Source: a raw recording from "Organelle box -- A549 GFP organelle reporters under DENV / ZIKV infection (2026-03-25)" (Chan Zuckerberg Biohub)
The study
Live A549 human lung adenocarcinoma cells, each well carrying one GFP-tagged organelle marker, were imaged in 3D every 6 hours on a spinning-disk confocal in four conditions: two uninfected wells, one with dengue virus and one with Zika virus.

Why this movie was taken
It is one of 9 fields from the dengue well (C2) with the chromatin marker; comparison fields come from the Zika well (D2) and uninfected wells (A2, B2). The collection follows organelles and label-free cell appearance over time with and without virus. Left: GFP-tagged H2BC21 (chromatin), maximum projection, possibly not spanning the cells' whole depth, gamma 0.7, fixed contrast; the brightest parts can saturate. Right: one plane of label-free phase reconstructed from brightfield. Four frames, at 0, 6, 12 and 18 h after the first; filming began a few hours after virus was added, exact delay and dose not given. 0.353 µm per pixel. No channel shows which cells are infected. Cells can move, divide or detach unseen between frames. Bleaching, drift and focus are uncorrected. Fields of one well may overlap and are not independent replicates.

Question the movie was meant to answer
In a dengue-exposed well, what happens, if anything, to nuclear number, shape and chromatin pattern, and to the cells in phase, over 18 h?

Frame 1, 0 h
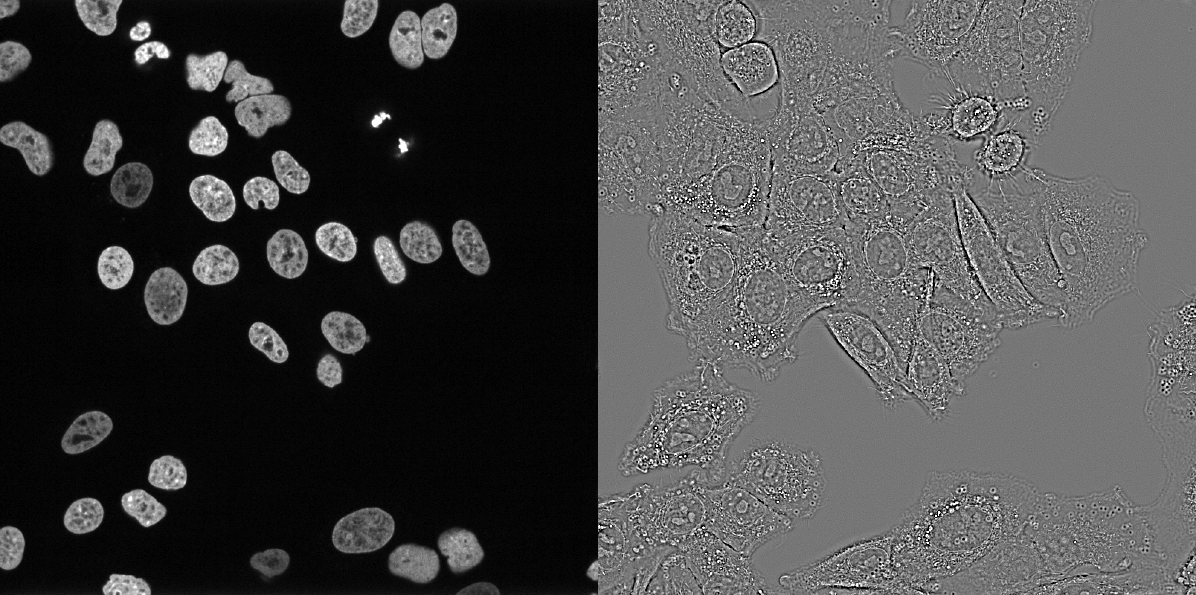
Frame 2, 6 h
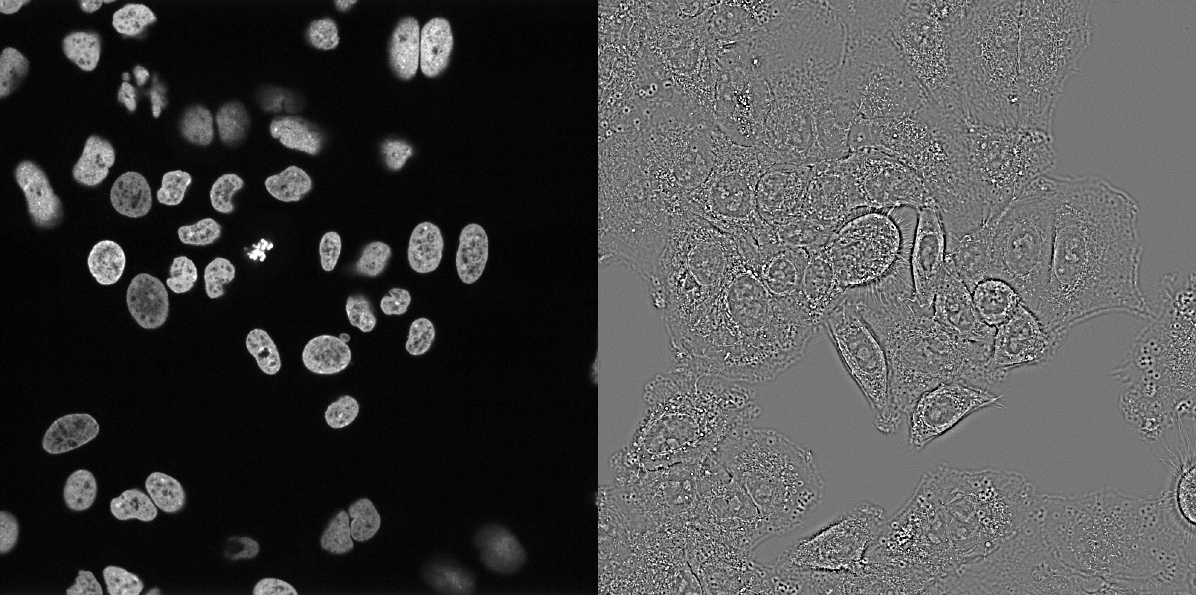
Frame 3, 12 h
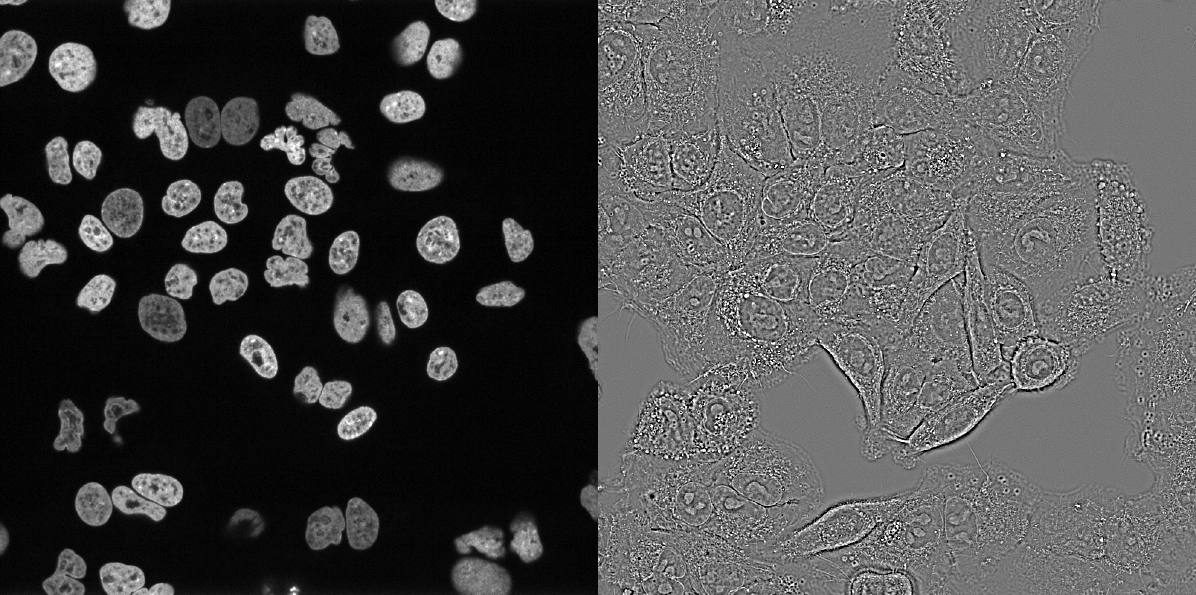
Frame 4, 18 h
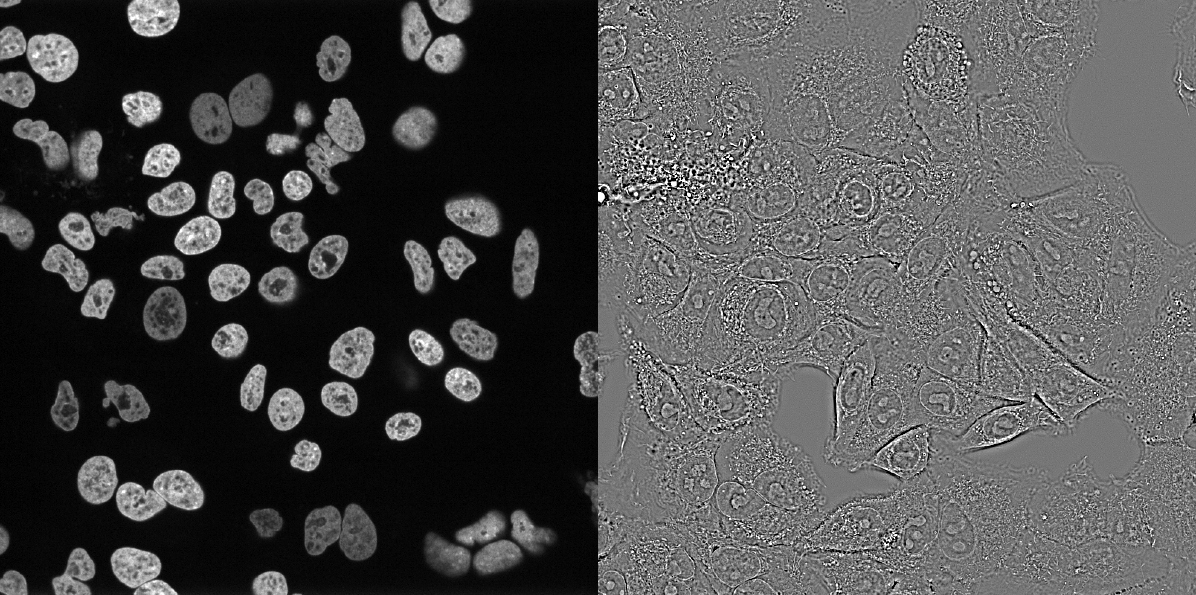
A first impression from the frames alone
Twin multilobed nuclei: one stays lobed, the other becomes two bodies joined by a strand without a visible mitosis. At 12 h two neighbours share a flower-like, many-lobed form with decondensed chromatin, suggesting sisters from one faulty mitosis. At 18 h one is still lobed; the other's site holds two small bodies joined by a thin H2B-positive thread. If no mitosis intervened, an interphase nucleus has been pulled apart along its lobes, which differs from an anaphase bridge. Six hours could hide a second division, and lobed nuclei also occur in uninfected fields.

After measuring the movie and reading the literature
Lobed nucleus later seen as two linked parts
In a dengue-exposed well, one of two neighbouring many-lobed nuclei is replaced six hours later by two small bodies joined by a short dim neck; the frames cannot show whether one nucleus changed shape and focus or an unseen division came between, and lobed and necked nuclei also occur without virus.

The deciding tests cannot be run: there are no z-slices, no frames between 12 and 18 h, and no envelope or cytoskeletal marker. What follows concerns one event.

Seen: at 12 h two neighbouring nuclei have many lobes and open, interphase-like chromatin. At 18 h the right one is still lobed with its GFP signal kept (about 472 to 459). At the left site are two small bodies joined by a dim neck, about 3 µm long and 2.5 µm wide, blurred rather than a fine thread.

Untested: that one nucleus became the two bodies, that no mitosis came between, that the twins are sisters, and any force or cause.

The two bodies carry about 60% of the left nucleus's earlier signal (365 against 604), and their edges are softer than their neighbours'. A nucleus partly outside the imaged depth would look so, and the maximum projection could turn a dim narrow middle, or an overlap, into a strand. Against this, such a loss is rare: 1 of 23 matched pairs in this movie, 9 of 120 overall, and loss of sharpness does not significantly go with loss of signal in this movie (p=0.095; it does in 2 of 6 movies). The 60% would also suit one daughter of an unseen division, and a neighbour may have divided in the same interval (706; then 289 plus 412; identity inferred).

Other movies argue for an ordinary background rather than a special event. One uninfected nucleus looks split at 12 h and bilobed at 18 h, yet it remains one connected object at low threshold and its signal changes twofold between frames. In the same field a metaphase at 0 h is followed by necked nuclei. Necked nuclei occur in 3 of 5 other movies, including uninfected and Zika fields. Low-solidity bodies are 26 of 160 here, against 43 of 280 in three uninfected movies; DENV_7 has 50 of 182, but that is one field.

I put shape change plus focus at about 45%, unseen mitosis 27%, mistaken identity or overlap 15%, true interphase separation 10%, a dying nucleus 3%. Interphase fragmentation without mitosis is already described in perturbed cells (PMC5527285), and interphase buds on a chromatin stalk in another line (PMC3206950). The record reports nothing on this. Nothing new is shown.

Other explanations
1) Unseen mitosis between 12 and 18 h, the pair being bridged daughters or one aberrant daughter (about 27%). For: 6 h is ample; the pair's 60% of signal fits one daughter; other mitoses give lobed or necked nuclei (metaphase at 6 h near a lobed pair at 12 h; uninfected metaphase at 0 h then a necked nucleus at 6 h); the neighbour at (308,195) may have divided in the same interval (706 at 12 h; 289 plus 412 at 18 h, a check, identity inferred). Against: no condensed stage seen; soft edges offer another cause of the loss. 2) Wrong identity, or cells overlapping in projection (about 15%). For: crowding, movement, a changed cell border in phase, rare size of the signal loss. Against: the neck; the right nucleus as landmark. 3) True interphase pulling-apart (about 10%): possible in principle (PMC5527285) but no mechanism is tested. 4) Dying nucleus (about 3%): no bright condensed chromatin. Sister origin of the two lobed nuclei: unproved; their signals differ by about 28% and no mitosis is visible at their site at 6 h.

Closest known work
Nearest: PMC5527285 (opened): myosin-phosphatase loss fragments nuclei through actomyosin, and removing a ROCK inhibitor from such cells fragments nuclei in interphase without mitosis. Same: nuclei breaking up in interphase, H2B time-lapse, cancer cells. Differs: perturbed cells, mainly HeLa, with envelope markers. PMC3206950 (opened): interphase budding with a thin chromatin stalk in COLO 320DM, live imaging; differs in that the buds are micronucleus-like and lie in cytoplasmic blebs. PMC12863304 (opened): paclitaxel deforms interphase nuclei; in its data multimicronucleation always followed mitotic exit; it cites reports of division-independent fragmentation. PMC10322708 (not opened; abstract only): micronuclei and chromosome bridges as common cancer aberrations. What is left as new: nothing shown; only the untested possibility that it happens spontaneously in A549.

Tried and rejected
Dengue effect: low-solidity bodies 26 of 160 here (0.16), 50 of 182 in DENV_7 (0.27), 16 of 113, 19 of 104 and 8 of 63 in uninfected movies (0.14, 0.18, 0.13), 17 of 116 in ZIKV_3 (0.15) (the same nuclei recur over frames and touching nuclei inflate the count); DENV_7 is one field, so no virus effect is claimed. Focus as proved cause of the lost signal: rejected, the correlation is not significant in this movie. A wide window around the pair gives 490 but takes in parts of neighbours, so it is not usable. Signal doubling as a mark of mitosis: no proof either way, as a dividing G2 nucleus conserves its total. Tracing the twins back to 0 and 6 h: ambiguous, with nuclei out of focus at 6 h. Phase borders do not settle whether the bodies share a cell. My first reading of the uninfected nucleus as splitting and rejoining: withdrawn, since thresholding finds one connected object at 12 h.

